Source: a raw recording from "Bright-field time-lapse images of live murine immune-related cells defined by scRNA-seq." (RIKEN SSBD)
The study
The depositors filmed single live mouse cells in bright field, isolated each with an automated cell picker, and profiled it by single-cell RNA sequencing to assign its type. One set covers three cell lines (T cell, leukemia, hematopoietic progenitor); another covers primary blood CD4+ T, CD8+ T and B cells.

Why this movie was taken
It is one of many recordings pairing a cell's appearance over time with its sequenced type, and was not chosen for any event. This cell was assigned to the hematopoietic progenitor line; the three lines were apparently imaged as a mixture (inferred from the file name). Greyscale transmitted light, one focal plane, Nikon Ti2-E, 20x objective; no label, so brightness is optical contrast and depends on focus. 30 frames, 1 min apart, 0 to 29 min. The field is a 32 x 32 µm crop, enlarged 4x to 0.08 µm per pixel, with fixed contrast and no frames dropped or averaged. The crop appears re-centred on the cell in each frame, so travel across the dish cannot be read. No treatment is recorded; medium, temperature and substrate are unknown.

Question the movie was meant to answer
What do the outline, surface and internal texture of a single cell of this type look like over about half an hour, and do they change?

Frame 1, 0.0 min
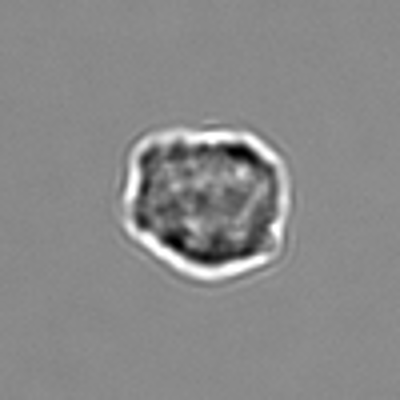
The cell is a single mouse blood progenitor from a cultured line, of a kind usually grown in suspension and kept proliferating by cytokines or oncogenic signalling. Progenitors like this carry a large nucleus in a thin shell of cytoplasm packed with ribosomes, mitochondria and vesicles. Beneath the membrane lies an actin cortex, which myosin II keeps under tension; membrane folds and microvilli hold spare surface. In related blood cells, shifts in actin assembly, cortical tension or membrane attachment round the cell up, ruffle it or push out blebs within seconds to minutes. Sampling once a minute will therefore show which shapes persist, but can miss a bleb's full cycle.

At the start the cell is compact, nearly 14 µm along its longest diagonal and about 12 µm at its narrowest, without a long protrusion, a trailing uropod or a division furrow. Its outline is bluntly angular rather than circular, so cortical tension or membrane support probably varies around the edge, and a small notch beside one corner may be a fold or a small bulge. The continuous, sharp border and finely mottled interior fit an intact cell, though one frame cannot prove viability. The mottling probably combines organelles, surface folds and nuclear texture; without a label, neither the nucleus nor the pale oblique streak can be identified securely.

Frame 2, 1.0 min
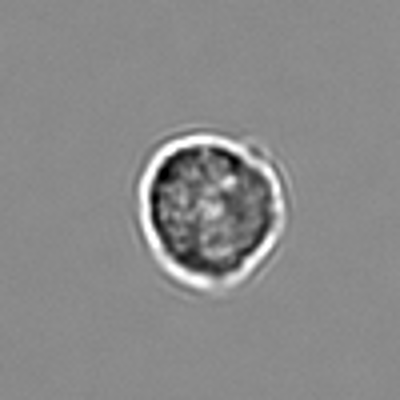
The progenitor has rounded up within a minute: its corners have smoothed into a nearly circular outline, its longest span has shortened from nearly 14 to about 12.5 µm, and its projected area has fallen by about an eighth. The cortex probably did this, with myosin II tension drawing the edge toward an even curve while slack membrane went into folds. The smaller outline need not mean lost volume, because the cell may have become taller or, if loosely held, rolled to show another side.

Rounding is incomplete. One shoulder carries a shallow dent with a faint, thin-edged bump outside it, perhaps a small bleb or ruffle. The earlier corner notch is gone from its place, so it either flattened or was carried round by rotation.

The mottling has also rearranged and the oblique streak is no longer visible, so that streak was not a fixed structure in this view. Organelle movement, rotation or a focus shift could each explain this. The initial angular shape was therefore transient, which favours an active cell surface.

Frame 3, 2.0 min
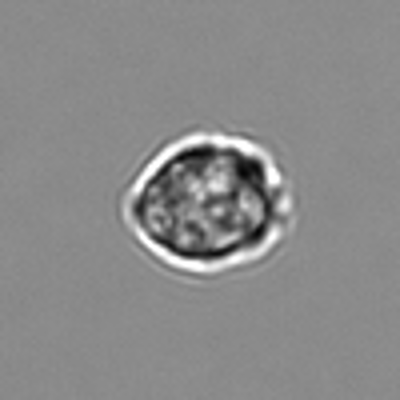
The progenitor has left its rounded state within a minute and become lemon-shaped, about 13 µm long and 11 µm wide, with one end drawn to a blunt point. Its projected area is about the same, so the cell has probably redistributed its contents rather than swollen. Uneven cortical tension could do this by squeezing the flanks while the ends yield, although a lopsided cell rolling onto another side would look similar.

At the end opposite the point, the border is interrupted and a small bump about 1–2 µm wide sits just outside the dark inner margin. This is probably a bleb, pushed out by internal pressure where the membrane is weakly held, or else a ruffle seen edge-on. It lies further round the edge than the earlier shoulder bump, so it could be new or the same one carried by rotation.

The mottling has rearranged again. The rounding was therefore a passing shape, but two distinct ends do not yet establish polarity or migration.

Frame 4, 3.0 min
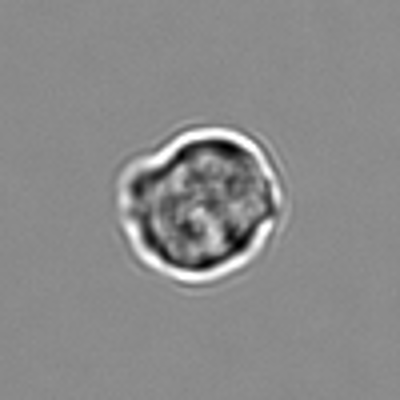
The progenitor now pushes a broad, low lobe out of the side where it was bluntly pointed a minute ago, while the rest of the body rounds up to about 12 µm across. The lobe is roughly 4–5 µm wide and stands only about 0.5–1 µm proud, with a concave shoulder on one flank. Its faint, smooth border fits a bleb, in which contractile pressure drives cytoplasm under membrane that has come loose from the cortex. A blunt actin-driven protrusion is also possible, and darker material inside the lobe could be cytoplasm that has entered it or cortex re-forming beneath its membrane.

At the opposite end the earlier bump is no longer separate, and only a small step in the border remains. It probably retracted, as blebs do once cortex rebuilds and contracts, although rotation could have carried it out of view or around the cell. The mottling has changed again, so rolling remains a live alternative. The broader lobe strengthens the case for an active surface, but not yet for lasting polarity.

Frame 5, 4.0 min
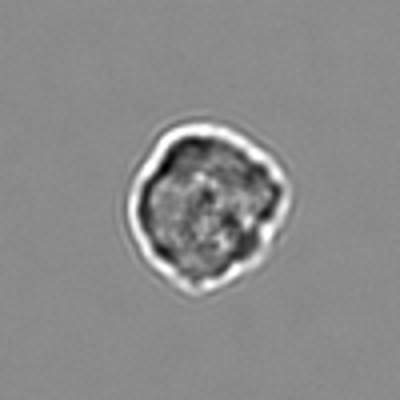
The progenitor has lost its broad, low lobe within a minute, and its surface activity now shows on the opposite side. Where the lobe stood, a smooth, continuous border with a dark margin beneath it has returned. This fits a bleb whose membrane regained an actin cortex and was pulled in by myosin II; in other cells, retraction typically takes about a minute or two (PMC4632591).

The far side now swells into a blunt bulge about 4 µm wide, separated by a sharp notch from a smaller, fainter-edged bump. Another flank ends in a small point. The notch lies close to the earlier step in the border, so cortex or membrane attachment may be weak there, and the bulge may have grown beside it. Pressure released as the lobe retracted could have helped, but that is a guess.

Rolling could instead have carried the lobe to a new position, and the rearranged mottling does not exclude it. Protrusion on alternating sides argues against a stable front and rear.

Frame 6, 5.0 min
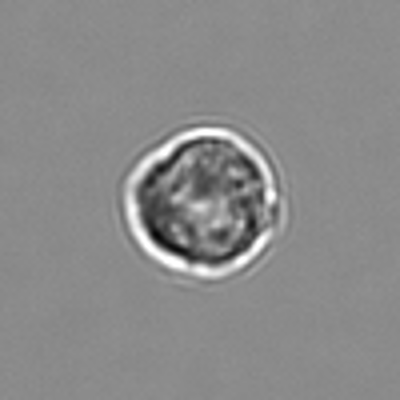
The progenitor has pulled in most of its protrusions and become more compact, its longest span falling from about 13.5 to 12.5 µm. The blunt bulge, the sharp notch beside it and the small point have all gone, leaving mostly smooth edge with a dark margin beneath. Renewed cortex contracting under the membrane would explain this, as in the lobe's earlier loss, although the cell could also have become taller.

The same side is not quiet, however. Near the former notch, the border is interrupted over roughly 2–2.5 µm, with a faint, thin-edged bump just outside it. This is probably a small new bleb, or the remnant of the earlier bump. Repeated activity here would suit a patch of weak membrane–cortex attachment, but rearranged mottling means rotation could have brought a different patch to this edge.

On the opposite side, a shallow dent has deepened beside a blunt shoulder, so tension is probably still uneven around the cell.

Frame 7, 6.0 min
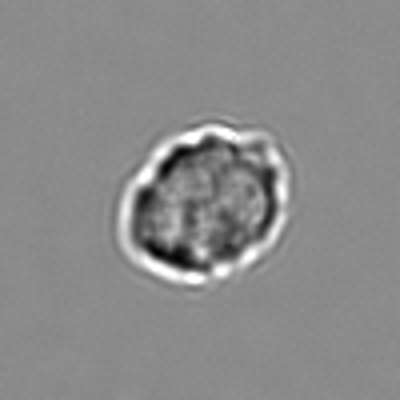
The progenitor has spread out of its compact shape and roughened its edge, growing from about 12 to 14–14.5 µm along an oblique axis while staying roughly 11.5 µm across. Its projected area now looks modestly larger, which more probably means flattening or rolling to a broader face than swelling within a minute.

At one end of the long axis the cell bears a new corner lobe, 3–4 µm wide, with a fainter border. A dark line crosses its base, continuing the body's inner margin. This suits a bleb lifted off an old cortex, though a ruffle could look similar. The border that was interrupted at 5 min is now nearly continuous with a dark margin beneath, so that bump probably retracted or rotated away.

Elsewhere the edge has become scalloped, as expected if membrane folds or cortical tension vary over a micrometre or two. The interior mottling is finer and lower in contrast; rotation or a height change could explain this, and the nucleus remains unidentified.

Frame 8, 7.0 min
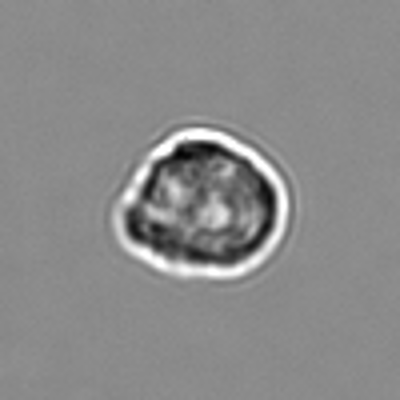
The progenitor has pulled in its corner lobe, and the surface there is smooth again, with a continuous dark margin beneath the border. This is the third larger protrusion lost within a minute, as expected if actin cortex re-forms under a bleb and myosin II contracts it. The scallops have mostly flattened too, so those folds were short-lived.

The opposite end now tapers into a blunt nose about 3–4 µm wide, with a shallow concave shoulder on one flank and a fainter border at its tip. Dark material reaches almost to that tip, so this is probably a cytoplasm-filled bulge, either a broad bleb or an actin-driven protrusion. The cell remains about 14 µm long, but its long axis has swung round. Alternating ends again argue against a stable front, although rolling could have moved the earlier lobe.

The mottling is coarser, with a pale spot about 2 µm across near the centre. The thicker, brighter border suggests that a height or focus change contributes, so this need not be a new organelle.

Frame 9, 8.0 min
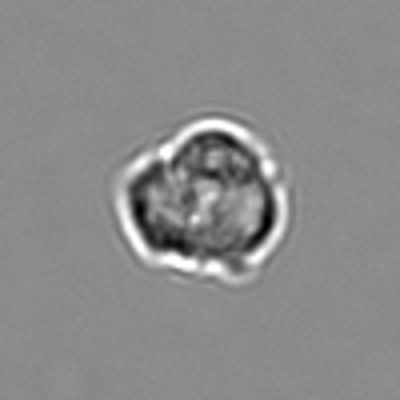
The progenitor is now active at several places on its surface at once. Between two notches it has set off a broad dome about 8 µm wide and 3 µm high from notch level, the largest bulge so far, where a minute ago the edge was smooth with a dark margin. The dome hardly stands beyond the general circle of the cell, and the projected area is unchanged, so pinching-in at the notches probably shaped it as much as outward growth did. A broken dark band crosses its base, perhaps the old cortex or a constricted zone. The dome has a dark margin of its own and mottled contents, so it is probably more than a fresh, clear bleb: it holds cytoplasm and organelles, with cortex at its edge. The notches do not establish a division furrow.

The tapered nose has broadened into a blunt, angular flank, so it was not a lasting front. Opposite the dome, a faint-edged bump 2–3 µm wide has lifted from a previously continuous border, probably a small bleb.

The central pale spot has become an irregular streak with a small bright point, which argues against a fixed vacuole. The coarse mottling around it has nevertheless partly kept its place, so the cell probably deformed here more than it rolled.

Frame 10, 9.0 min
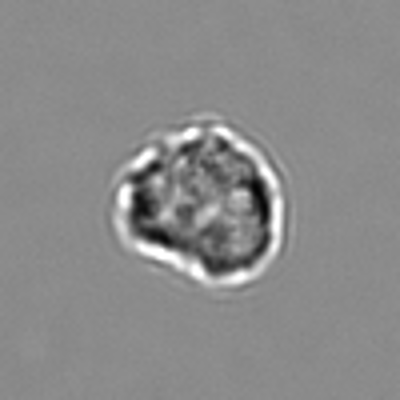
The progenitor has merged its large dome back into the body, making a more compact, bluntly three-cornered cell about 13.5 by 12 µm. The cell kept about the same span through the dome and the same projected area, while the notches beside the dome flattened and the dark band at its base broke up. This looks less like simple retraction than loss of the constriction: the old cortex probably came apart or relaxed there, letting the dome's contents rejoin the body.

On the opposite side, where the faint bump stood, a rounded bulge 5–6 µm wide now has a dark margin right up to its border. Cytoplasm has probably filled it and cortex may be re-forming, while the neighbouring flank has become flat to slightly concave. Near the dome's former notch the border is broken into short segments, perhaps small folds or blebs.

A pale central streak and a dark spot beside it resemble a pair seen a minute ago, shifted by about a micrometre, and the coarse interior pattern as a whole is partly retained. Large rolling is therefore less likely here than real surface remodelling.

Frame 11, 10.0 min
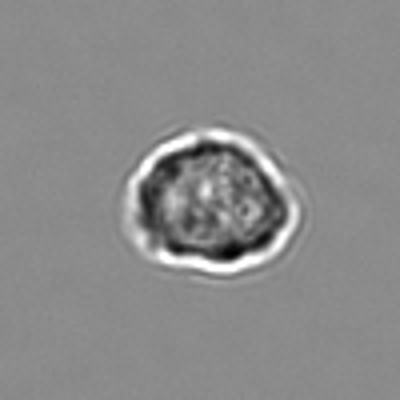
The progenitor has resealed its most irregular edge and narrowed into a lopsided oval, about 14 µm long and 11.5 µm across. Near the dome's former notch, the broken border segments have become one smooth arc with a continuous dark margin. Actin cortex probably re-formed there and, under myosin tension, drew the small folds or blebs flat.

The rounded bulge is no longer distinct, and the cell now tapers to a blunt point at one end. The cell may have squeezed that bulge into the taper, or turned partly in the plane of the dish, since the flattened flank and bulge also seem to have shifted round together. Turning alone would not close the broken border.

Opposite the point, the border is faint over about 3 µm, probably a low new bleb or an edge out of focus. The streak-and-spot pair is no longer recognisable amid finer mottling, so its support for limited rolling does not extend to this minute.

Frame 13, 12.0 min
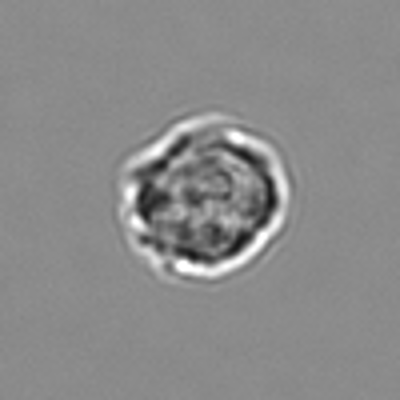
The progenitor first sealed its weak edge and then, within the last minute, lifted membrane at two separate places. By 11 min its taper had blunted, and the faint border at the other end had become sharp with a dark margin beneath, as expected if cortex re-formed there. A small corner just above that edge stayed faint-bordered over a patch of dark material, perhaps a small filling bleb, and the border is still weak near there at 12 min.

By 12 min a pale cap about 4 µm wide and 1–1.5 µm high stands on a flank that was smooth a minute before. The dark margin partly continues beneath it, like an old cortex left behind, so this is probably a young bleb not yet filled with organelles. A lower, thin-edged bulge has lifted near the edge that had just sealed, with broken dark patches inside that could be cytoplasm entering or cortex re-forming. Repeated lifting there suits weak membrane–cortex attachment, although rotation could have brought another patch round.

The cell is now about 13 µm long and 12–12.5 µm across, rounder than at 11 min. The mottling has largely rearranged since 10 min, and the curved line inside cannot be called the nuclear edge.

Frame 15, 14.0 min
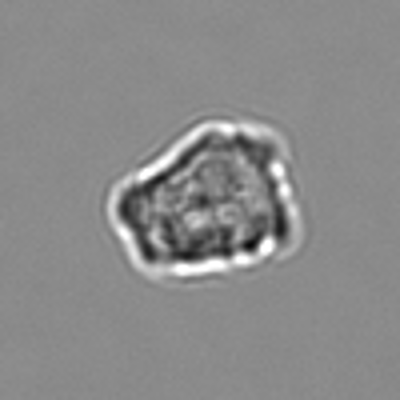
The progenitor turned both of its young blebs into broad, filled lobes, then partly levelled them while lifting membrane elsewhere. By 13 min, a dome 7–8 µm wide stood where the pale cap had been, and the thin-edged bulge had become a second rounded lobe. Both had a continuous dark margin right to the border, as expected if cytoplasm flowed in and cortex re-formed beneath the membrane. With a third corner, the cell was three-lobed.

By 14 min the dome's concave shoulder had straightened, probably as tension drew the surface taut between lobes, leaving the cell angular and about 15 µm long by 12–12.5 µm wide. The flattened flank's beaded border became more continuous, so small folds there may have smoothed.

Beside the old dome, a new faint-edged bump about 4 µm wide has dark material inside, probably a bleb already filling. Another, at the third corner, was present at both 13 and 14 min; it either outlasted the minute or re-formed there. Inside, the coarse mottling partly kept its place through both minutes, including a dark spot beside a pale patch near the centre at 13 and 14 min. That makes large rolling unlikely here: the cell itself probably changed shape.

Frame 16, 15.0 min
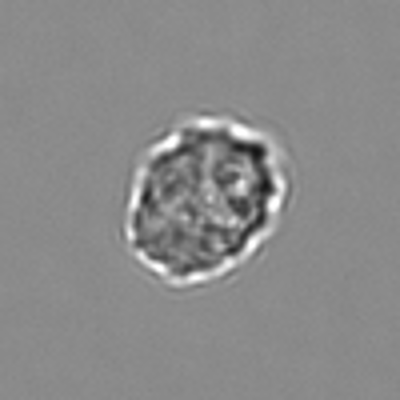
The progenitor has drawn its lobes back into the body and become a more compact oval within a minute, shortening from about 15 to 14 µm while staying roughly 11.5–12 µm across; its projected area fell by about a tenth. The blunt lobe at one end, the third corner's bump and the long straight flank have all gone. Contraction of a re-formed cortex under myosin II would explain such a cell-wide change better than the retraction of one bleb; rolling may add to it.

The new edge is finely scalloped, with bends every 2–3 µm around much of the cell, unlike the smoother rounding at 1 min. Membrane that covered the lobes has probably gathered into shallow folds rather than been removed. Near the newest bleb's former site, a low corner remains with a faint border and dense material beneath, perhaps that bleb's remnant, filled but not fully levelled.

The bright border and dark margin have both thinned and the paired pale spots are no longer recognisable, so a height or focus change is likely too.

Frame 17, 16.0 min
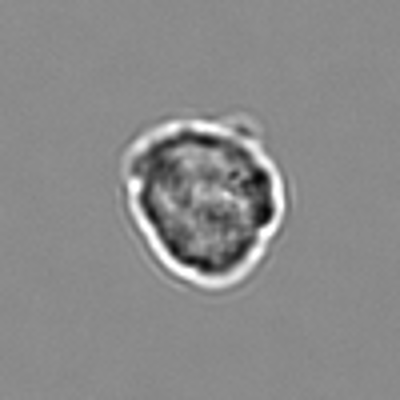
The progenitor has smoothed out its fine scallops within a minute and become a blunt egg about 14 by 12 µm, its edge now mostly taut. The shallow folds probably opened as the cortex re-tensioned. However, the border and dark margin have both thickened, so a taller cell or a focus shift could be hiding small folds.

Blebbing continues locally. On one shoulder a thin-edged bump about 3 µm wide and 1 µm high sits outside a border that runs unbroken beneath it, with a small dark spot inside. This is probably a bleb lifted off a cortex left in place, or a ruffle lying above or below the main edge. It lies roughly 3 µm round from the faint-edged corner, now sealed, so modest rotation could link them.

On the opposite flank, a low bulge with a faint border and dark contents suggests a second bleb already filling. Near a new notch, dense material has gathered under the edge, but its identity is unknown.

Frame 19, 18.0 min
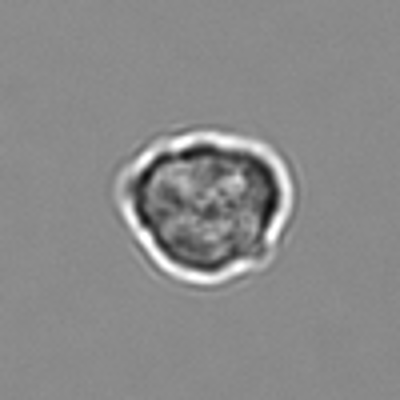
The progenitor pushed out and reabsorbed another lobe in about two minutes. By 17 min the shoulder bump had gone, and a lobe about 5 µm wide stood out beside the notch, where dense material had gathered at 16 min. Its dark contents suggest that this material was cytoplasm pressed against a yielding edge and then forced outward. Meanwhile the opposite upper flank broke into short segments, probably folds or small blebs.

By 18 min both sites have resealed, with a continuous dark margin as expected of re-formed cortex. The cell is now a broad oval, about 14 by 12 µm. A new faint-edged bump about 2 µm wide sits just beyond the old notch, probably a young bleb.

On the opposite side, a faint-edged corner with dark material beneath is present again in roughly the place it held at 16 and 17 min. Persistently weak membrane–cortex attachment could explain this, but faint borders have come and gone on this flank before, and the mottling is largely rearranged by 18 min. A bleb re-formed there, or another patch rolled round, would look the same, so the corner does not rule out rotation. A ringed spot seen inside at 17 min did not last.

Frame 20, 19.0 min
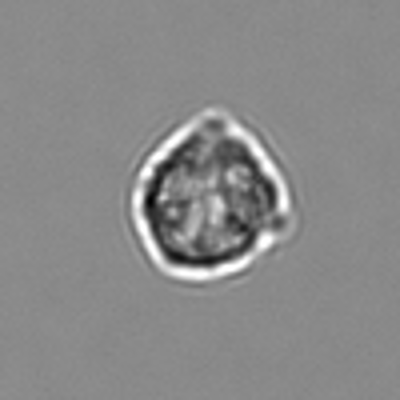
The progenitor has drawn a side that was broad and smooth a minute ago into a blunt point, while sealing the faint-edged corner seen since 16 min. It is now teardrop-shaped, about 14 by 12 µm, with its long axis swung round. The faint-edged tip, about 3 µm wide, holds a small dark body, and the dark margin beneath it is interrupted. Pressure has probably pushed cytoplasm through a gap in the cortex, but the straight flanks also suit an actin-driven tip or a taut surface.

The other small bump persists about 2.5 µm further round the edge, now also with a dark body inside, so it may be the same bleb filling. Turning alone cannot explain both sites: they were almost opposite each other and are now only a little over a quarter-turn apart. Rolling remains possible. The coarser mottling and pale streaks remain unidentified.

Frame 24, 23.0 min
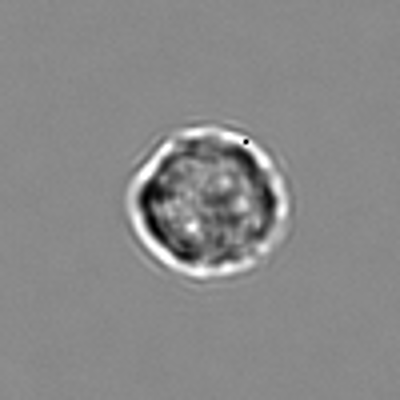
The progenitor has entered a quieter, rounder phase: it drew in its teardrop tip within a minute and has shown no large lobe in the four minutes since. Its longest span fell from about 14 to 12.5-13 µm, as expected if a re-formed cortex contracted under myosin II, though a taller cell would also look more compact. It was barrel-shaped at 21 min, nearly circular at 22 min and now has a low, blunt corner on one flank, so cortical tension still varies.

Small-scale activity continues. Where the tip had been, the border was broken by tiny bumps at 20 min, sealed at 21, broken again at 22 and is now nearly continuous, probably small blebs or folds that form and heal within a minute or two. Near the former side bump, a broad faint-edged bump is present again. Both sites could be locally weak in membrane-cortex attachment, but border breaks have appeared at many places in turn and the mottling has not kept its pattern, so chance or rolling could bring a break back to the same position. The sharp black dot on the border is probably a pixel artefact, not a granule.

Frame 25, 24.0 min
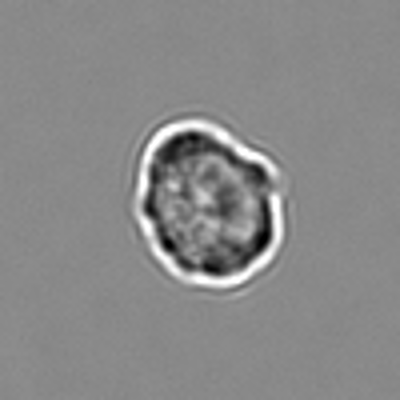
The progenitor has ended its quiet phase, stretching within a minute from a nearly round cell to a lopsided oval about 14 by 11.5 µm. One end has become a broad dome with dense material about 2 µm deep beneath its border, probably cytoplasm pressed there as cortical tension squeezed the flanks.

Next to the dome, across a newly concave flank, the cell raises a blunt corner about 3 µm wide. Its border is interrupted for 1–2 µm beside dark contents, which suits a filling bleb or a gap in the cortex. The former side-bump site is sealed, with a dark margin beneath. A turn of about 45° in the plane of the dish could have carried that weak patch to the new corner, but would not by itself create the dome or lengthen the cell.

A pale curved line separates the dome's dense material from the mottled interior. It could be the nuclear edge, but earlier lines like it did not last.

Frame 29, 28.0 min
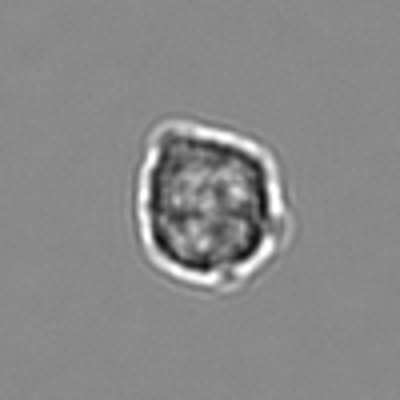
The progenitor has again shifted its surface activity from one end to the other. By 25 min it had drawn the dome and corner into a barrel about 13 by 11 µm, its border broken at several places, probably by small blebs or folds left as the surface shrank. It lengthened to about 14 µm at 26 min, and most of the border sealed except one beaded flank. By 27 min a blunt nose about 3 µm wide, faint-edged with dark contents, stood beside that flank, suggesting that cytoplasm had been pushed into a weakly supported patch of cortex.

By 28 min the flank has sealed and the nose is a lower corner, displaced toward it; partial retraction and a modest in-plane turn could both contribute. Across the cell, two small bumps now interrupt an edge that was smooth a minute ago. One has a thin outer edge, the other a dark body inside; both are probably young blebs. Turning alone would not create them, and no lasting front has formed.

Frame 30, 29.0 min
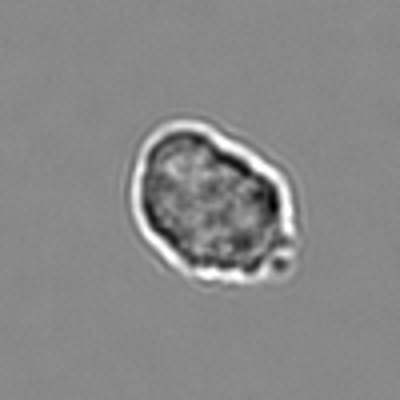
The progenitor ends the movie by stretching obliquely to about 15.5 µm, small tip bump included, while staying roughly 11 µm across. The weak corner has sealed and filled into a broad, smooth dome with a continuous dark margin. The flank beside it has turned slightly concave over a thick margin, as expected if cortical tension squeezed cytoplasm toward both ends.

At the opposite end, the two bumps, about 6 µm apart a minute ago, are replaced by a cluster at a single corner. A bump about 2 µm wide holds a compact dark body outside a bright boundary, next to a second dark gap in the border. They are probably narrow-necked, filling blebs, but an attached vesicle is possible. The neighbouring edge is beaded, suggesting folded membrane.

Over 29 minutes, the cell repeatedly pushed out and reabsorbed lobes without keeping a front, dividing or visibly fragmenting. This favours reversible cortical remodelling, with some rolling. Whether it is normal for this line or a stress response remains unknown, as does this last bump's fate.

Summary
The progenitor's outline is set by its actin cortex, the myosin II tension within it, and the membrane's attachment to it. Where cortex or attachment weakens, internal pressure can push out a bleb, which re-formed cortex then pulls in. This mechanism is known from other cells (PMC9337749, PMC4632591) and inferred here, because nothing was labelled.

The cell began bluntly angular (0 min), rounded (1 min), then raised lobes and small bumps on changing sides (2-8 min). The largest, a dome about 8 µm wide set off by notches at 8 min, merged back by 9 min. A pale cap and a thin-edged bulge at 12 min became filled lobes at 13 min, and the cell drew in to a more compact oval at 15 min. Another lobe and a teardrop tip followed (17-19 min). A quieter, rounder phase with only small bumps lasted from 20 to 23 min. The cell stretched at 24 min, moved its activity between ends (25-28 min), and finished about 15.5 µm long with a cluster of bumps at one corner (29 min). It neither divided nor visibly fragmented, and kept no lasting front.

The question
The movie answers the question clearly for outline, and partly for surface and interior. The outline does change: the cell is compact at 5 min, a lopsided oval at 10 min, a broad oval at 18 min and elongated at 29 min, with spans of roughly 11-15.5 µm. Much of each shape is lost within a minute, so successive frames are often snapshots of different shapes and faster cycles are missed. Its surface alternates between smooth, scalloped and bumpy (5, 15, 16 and 29 min), but bleb, ruffle and fold cannot be fully separated, and focus alters how bumpy the edge looks. The interior stays mottled. Its pattern usually rearranges within a minute, which rolling and focus could explain, and the nucleus was never identified. One cell cannot show what is typical of the line. Three other progenitors of the set also changed shape, but one of them became mostly round and smooth. Of two leukemia cells, one stayed round and one was elongated with broad protrusions, so shape activity alone does not mark the type.

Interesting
1. The cell probably changed shape rather than merely rolled during its most lobed episodes. Its coarse interior pattern was partly retained from 7 to 9 min and from 12 to 14 min, while the dome and the three-lobed form came and went; over most other minutes it was no more alike than in unrelated frames. Confidence is moderate. Three-dimensional imaging with a nuclear and a membrane label would separate deformation from rolling.

2. Persistently weak cortical patches and side-to-side coupling are not established. A faint-edged corner appeared at 16, 17 and 18 min, and the border at the former teardrop tip broke at 20 and 22 min. Yet over the whole movie faint patches barely outlast a minute, and they favour two directions that uneven lighting could produce. The most protruding point jumps to the opposite side no more often than expected by chance. Imaging actin, phosphorylated ezrin and a membrane marker every few seconds, with the cell held still, would test both ideas.

3. At 29 min a bump held a compact dark body outside a bright boundary. It could be a narrow-necked bleb, an attached vesicle or early shedding, perhaps under stress. The structure is clear but its identity is not. Longer filming with a membrane dye, annexin V and a viability dye would help separate these.

